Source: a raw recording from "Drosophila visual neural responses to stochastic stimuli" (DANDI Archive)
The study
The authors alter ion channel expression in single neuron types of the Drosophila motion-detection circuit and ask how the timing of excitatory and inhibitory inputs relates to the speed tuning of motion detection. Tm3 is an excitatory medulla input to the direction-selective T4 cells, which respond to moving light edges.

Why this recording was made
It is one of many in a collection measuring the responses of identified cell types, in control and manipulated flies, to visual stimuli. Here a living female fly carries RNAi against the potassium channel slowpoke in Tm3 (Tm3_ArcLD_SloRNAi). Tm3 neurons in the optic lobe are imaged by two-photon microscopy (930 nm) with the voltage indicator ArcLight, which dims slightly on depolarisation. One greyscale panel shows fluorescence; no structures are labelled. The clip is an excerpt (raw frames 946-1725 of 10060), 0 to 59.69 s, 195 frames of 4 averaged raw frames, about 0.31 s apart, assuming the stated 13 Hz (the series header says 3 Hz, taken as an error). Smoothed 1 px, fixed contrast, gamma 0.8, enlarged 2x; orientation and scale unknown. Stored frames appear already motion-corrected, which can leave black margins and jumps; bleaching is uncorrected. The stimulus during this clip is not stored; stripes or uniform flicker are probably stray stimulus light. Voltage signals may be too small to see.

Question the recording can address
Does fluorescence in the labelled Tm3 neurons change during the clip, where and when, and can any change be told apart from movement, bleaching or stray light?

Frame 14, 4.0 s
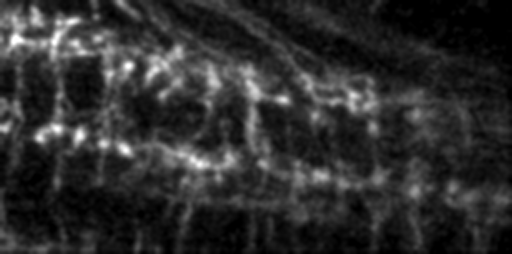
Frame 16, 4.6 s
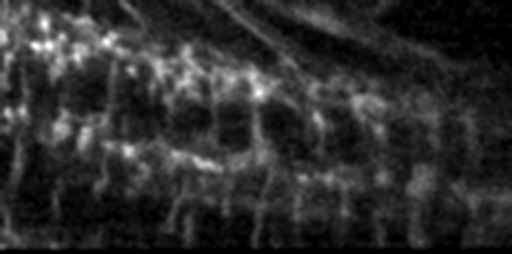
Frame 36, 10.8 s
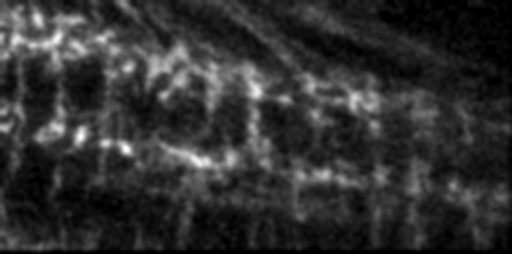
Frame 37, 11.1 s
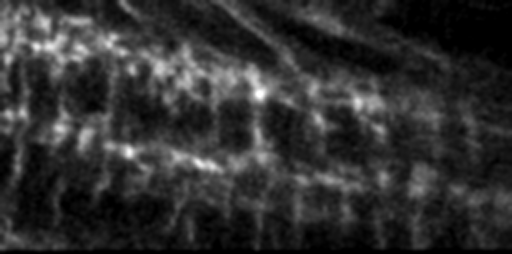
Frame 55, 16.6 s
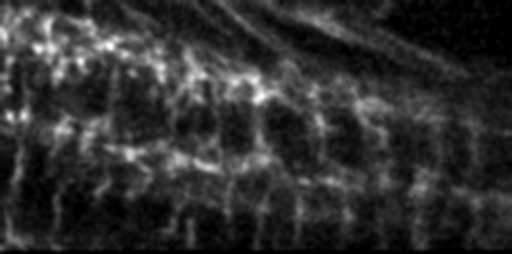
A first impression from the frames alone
Shared Tm3 dimming that recurs about every ten seconds and recovers each time. Seen (frame measurements in the notes): the field dims by about 3-7% with troughs near 4, 14, 24, 34 and 44 s and a weaker one near 55 s. The cleanest case is 32.6-34.2 s, where knots, shafts and branches keep their arrangement while light falls about 5%, then returns by about 36 s. Branch structure has no matching rhythm. Known: ArcLight dims on depolarisation, and Tm3 is excited by light increments. Inference: weak, widespread Tm3 depolarisation to a repeating stimulus is a candidate. The fibres outside the neuropil dim too, which fits either passive voltage spread through the cell or a cycle in laser power. The period depends on the assumed 13 Hz.

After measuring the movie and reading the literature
Voltage-dye glow sinks during each stimulus bout
In three of three flies whose Tm3 visual neurons were made to express less of a potassium channel, the glow of a voltage dye fell slowly by a few percent during each five-second bout of flicker, probably stray stimulus light, and came back in the next five quiet seconds, whereas the one usable control fly showed no such change.

The tests that would settle cause are missing: stimulus times, laser power, a voltage-insensitive label and matched controls are not in the data. What follows is timing and size, not mechanism.

Tm3 neurons carry light-increment signals to T4, the detector of moving bright edges. Here they carry ArcLight, which dims on depolarisation, and RNAi against the potassium channel slowpoke. The first reader saw the field dim and recover about every ten seconds. That is real: one spectral peak at 10.0 s, ten times the median amplitude at other frequencies.

The movie also holds a marker. Nearly empty pixels flicker strongly for five seconds and weakly for five, probably stray screen light. The onset is at 1.8-3.0 s of the 10 s clock in 5 of 6 flies, from clips minutes apart in their sessions. Aligned to this marker, tissue light slopes down in 18 of 18 active halves and up in 18 of 18 steady halves, across 3 of 3 slowpoke-RNAi flies. The late change is -2.1 ± 0.6% in the main movie, with one of five cycles slightly positive, and -8.1 ± 0.8% and -4.5 ± 0.7% in the others. Control Ctl028 changes by -0.23 ± 0.46%, and a 4% ramp added to it is recovered as -3.34 ± 0.44%, so the measurement could have seen it. But that is one control, in another plane, with a weak marker and perhaps another stimulus. Ctl171 is too dim and Cac989 is at the start of its session; neither decides.

Processing is an unlikely source. Averaging four frames can alias flicker but would not give a change proportional to brightness. The stored motion correction could hide small shifts, yet position and sharpness do not differ between halves in the three flies. The excerpt shows only six cycles of each recording. A uniform loss through depth movement remains possible. A laser cycle is unlikely, given the marker, the control and the left-right gradient.

The dimming builds slowly. With equal parameter counts, filters of seconds beat near-steps in 3 of 3 flies, though two best values lie at the edge of the range. Slow summation of depolarisation could do this. So could acidification: ArcLight's fluorescent protein has a pKa near 7.1, and active Drosophila motor terminals dim a pH dye by about 9%, with slower recovery than here.

The reader's repeating stimulus is supported; Tm3 depolarisation is one of two live accounts. The source paper could not be opened and may already show this response. What is left as new is slow, stimulus-locked ArcLight dimming in three slowpoke-RNAi flies.

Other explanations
1) Laser-power or detector-gain cycle. For: fibres outside the neuropil dim too. Against: tied to the flicker marker in 3 of 3, absent in Ctl028, left-right gradient in the main movie. About 4%.
2) Additive stray light: explains the fast flicker; dark-pixel mean changes by only +1.7, -2.9 and +0.8 counts. About 1%.
3) Stimulus-evoked movement or focus shift. Against: late-ON against late-OFF sharpness and position are within 2 SE of zero in 3 of 3, and nearly all blocks dim (342, 396 and 393 of 398), where a depth shift would brighten some structures. For: 56 blocks in the main movie do not dim, and uniform depth loss without blur is not excluded. About 12%.
4) Spontaneous rhythm of slowpoke-deficient cells: marker is shared with controls. About 2%.
5) Acidification rather than voltage: for, slow ramp, whole-cell extent; against, recovery about as fast as the fall, unlike the slower recovery in PMC4282566. About 40% within the neural account.
6) Bleaching: excluded by recovery.

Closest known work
PMC4282566 (opened), nearest: Drosophila larval motor terminals acidify about 0.1 unit during an 80 Hz, 2 s train; pH dye falls about 9%; time constants 1.25 s down, 11 s back. Same: slow activity-linked dimming of similar size. Differs: cell, dye, electrical drive, slower recovery than fall. Left as new: slow dimming of ArcLight in Tm3 tied to a visual cycle, in slowpoke RNAi.
PMC4242678 (opened): super ecliptic pHluorin pKa near 7.1; ArcLight's voltage signal is not simply pH sensing.
PMC8371135 (opened): Tm9 calcium responses to 2 s flashes with 4 s intermediate background; different cell and signal.
PMC13211874, PMC13643278 (opened): no match to ArcLight, slowpoke or Tm3.
PMC9474608 (source): not openable.

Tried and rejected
Additive light as the cause. Locked in-plane frame-to-frame movement (p 0.40-0.70). Travelling wave: timing differs by at most 0.8 s between tiles, no shared order.
Against my reading or weak: global fast fluctuation is not significantly locked in Slo346 (p=0.23) or Ctl028 (p=0.07), and Ctl028 tile RMS has p=0.13; the marker is weak in Ctl028 (1.29) and not significant in Cac989 (1.15, p=0.08); marker-fixed windows halve the main effect, and a near-step fit there has the opposite sign; Cac989 has a 2.15% 10 s component, equal to its largest at other frequencies (2.16%), and its late-ON change is +2.65 ± 1.74%; Ctl028 shifts by -0.41 ± 0.16 px in x. Ten searches found no report of it.

